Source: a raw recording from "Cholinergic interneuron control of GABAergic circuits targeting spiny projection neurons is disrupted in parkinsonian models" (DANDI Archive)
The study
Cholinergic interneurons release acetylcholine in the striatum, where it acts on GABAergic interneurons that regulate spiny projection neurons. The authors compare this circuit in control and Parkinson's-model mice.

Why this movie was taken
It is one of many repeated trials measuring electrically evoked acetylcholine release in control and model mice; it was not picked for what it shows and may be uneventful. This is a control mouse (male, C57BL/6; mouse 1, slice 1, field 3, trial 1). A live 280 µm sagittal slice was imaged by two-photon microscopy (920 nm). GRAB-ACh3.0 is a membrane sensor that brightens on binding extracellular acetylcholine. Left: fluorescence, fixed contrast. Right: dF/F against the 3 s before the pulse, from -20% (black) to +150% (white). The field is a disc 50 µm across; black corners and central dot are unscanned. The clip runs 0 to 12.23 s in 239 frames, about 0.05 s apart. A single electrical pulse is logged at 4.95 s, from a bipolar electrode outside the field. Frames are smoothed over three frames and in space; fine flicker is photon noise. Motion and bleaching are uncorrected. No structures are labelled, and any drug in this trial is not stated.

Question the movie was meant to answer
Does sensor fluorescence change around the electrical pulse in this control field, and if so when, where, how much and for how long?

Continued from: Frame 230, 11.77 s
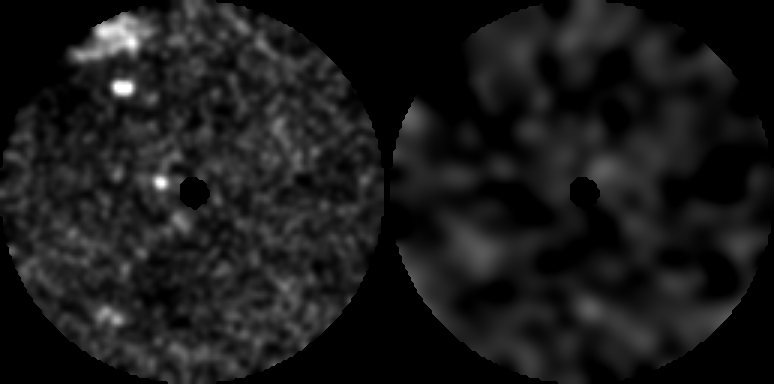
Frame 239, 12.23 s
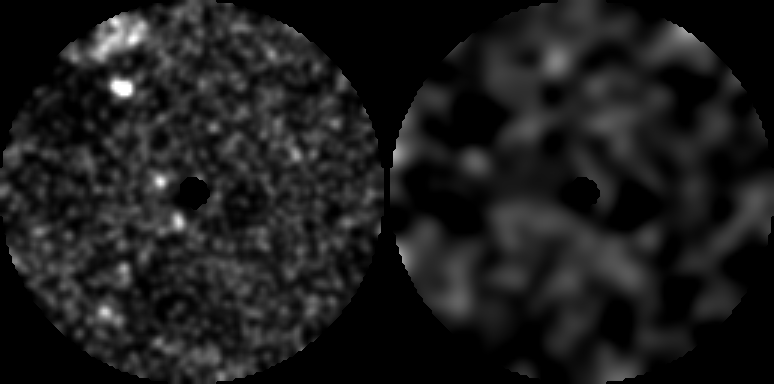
The striatal neuropil ends the recording near its pre-pulse state, with no second coordinated acetylcholine release 7.3 s after the pulse. The patch at 11.77 s lasts to 11.82 s but is gone by 11.92 s. Another near its site at 12.02 to 12.08 s has shifted and broken up by 12.13 s, so neither decays in place as a sizeable release should. At 12.23 s the bead just below the unscanned centre sharpens while the spot beside the centre and the edge patch dim, each by an amount photon noise can explain. The raised arc around the bead is broader than it and seen too late to follow.

Across the trial, one pulse evoked field-wide acetylcholine release: dF/F peaked near 95% within about 0.1 s, halved roughly 0.3 s after the pulse and fell to about 7% within 1 to 2 s, with that small residue gone by about 3.7 s. Sensor unbinding may stretch that decay. Faint local differences in gain could reflect sensor density as well as release. The movie establishes neither stable hotspots nor the effect on GABAergic interneurons.

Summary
Cholinergic interneurons supply the striatum with densely branching axons. Their acetylcholine acts on nicotinic receptors of some GABAergic interneurons, which inhibit spiny projection neurons, and acetylcholinesterase and diffusion clear it. GRAB-ACh3.0 reports only the acetylcholine step.

From 0 to about 4.8 s the slice rested: dF/F patches changed place without decaying at any site and were no stronger than photon noise predicts. Around the pulse logged at 4.95 s, acetylcholine rose across the neuropil almost together, probably because many axons fired at once. The slight lift at 4.88 s is this response spread backwards by smoothing. Average dF/F was about 45% at 4.93 s, 86% at 4.98 s and 95% at 5.04 s, fell to 40% by 5.29 s and 11% by 5.76 s, then lingered near 5 to 9% to about 7 s and reached baseline by about 8.7 s. A thin, sensor-rich process near the edge brightened and faded with the neuropil. Sensor unbinding may have stretched the decay, so free acetylcholine may have cleared sooner. No second coordinated release followed through 12.23 s; the field only drifted down slightly, by about 0.3% per second.

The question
Yes, fluorescence changes around the pulse, and the movie answers clearly when, how much and for how long, and partly where. Before the pulse the field average varies by less than 2% from frame to frame. It rises at 4.93 s, peaks at 4.98 to 5.04 s at about 95% above baseline, halves by 5.24 s, and is nearly gone about a second after the pulse except for a residue of about 7% that lasts some three seconds more. The rise spans most neuropil and the dim area that may be a cell body; only the brightest compact spots and the bright edge patch gain little. Central neuropil brightens a frame before the rim, but other fields of this study do the same, so this is probably the scan order and not a travelling front. Smoothing blurs onset by about a frame. One trial without a drug or no-pulse control cannot show reliability or prove action-potential-driven release; single pulses in three other control fields gave about 30%, about 90% and no detectable response.

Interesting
First, the brightest compact spot and the one beside the unscanned centre barely gain dF/F while surrounding neuropil roughly doubles. They are probably autofluorescent, perhaps lipofuscin, though saturated sensor is possible; I am moderately confident. Spectral imaging, sensor-free slices and a saturating agonist would separate these.

Second, no dip below baseline or rebound release follows the pulse; instead a small elevation lingers for about three seconds. It could be slowly cleared transmitter, renewed tonic release or baseline wander, and it could hide a brief pause. It was not evident in the two other responding control fields compared. Confidence in any one explanation is low. Cell-attached recording during imaging, an esterase inhibitor, and a muscarinic antagonist to reveal tonic sensor occupancy would test this.

Third, the evoked gain is slightly uneven, and part of that pattern persists from the peak into the decay. Denser release or slower clearance could cause it, but so could uneven sensor density or autofluorescence; confidence in stable hotspots is low. Averaging repeated trials in this field, with cholinergic axons labelled and esterase blocked in some, would test whether sites recur and whether clearance limits spread.

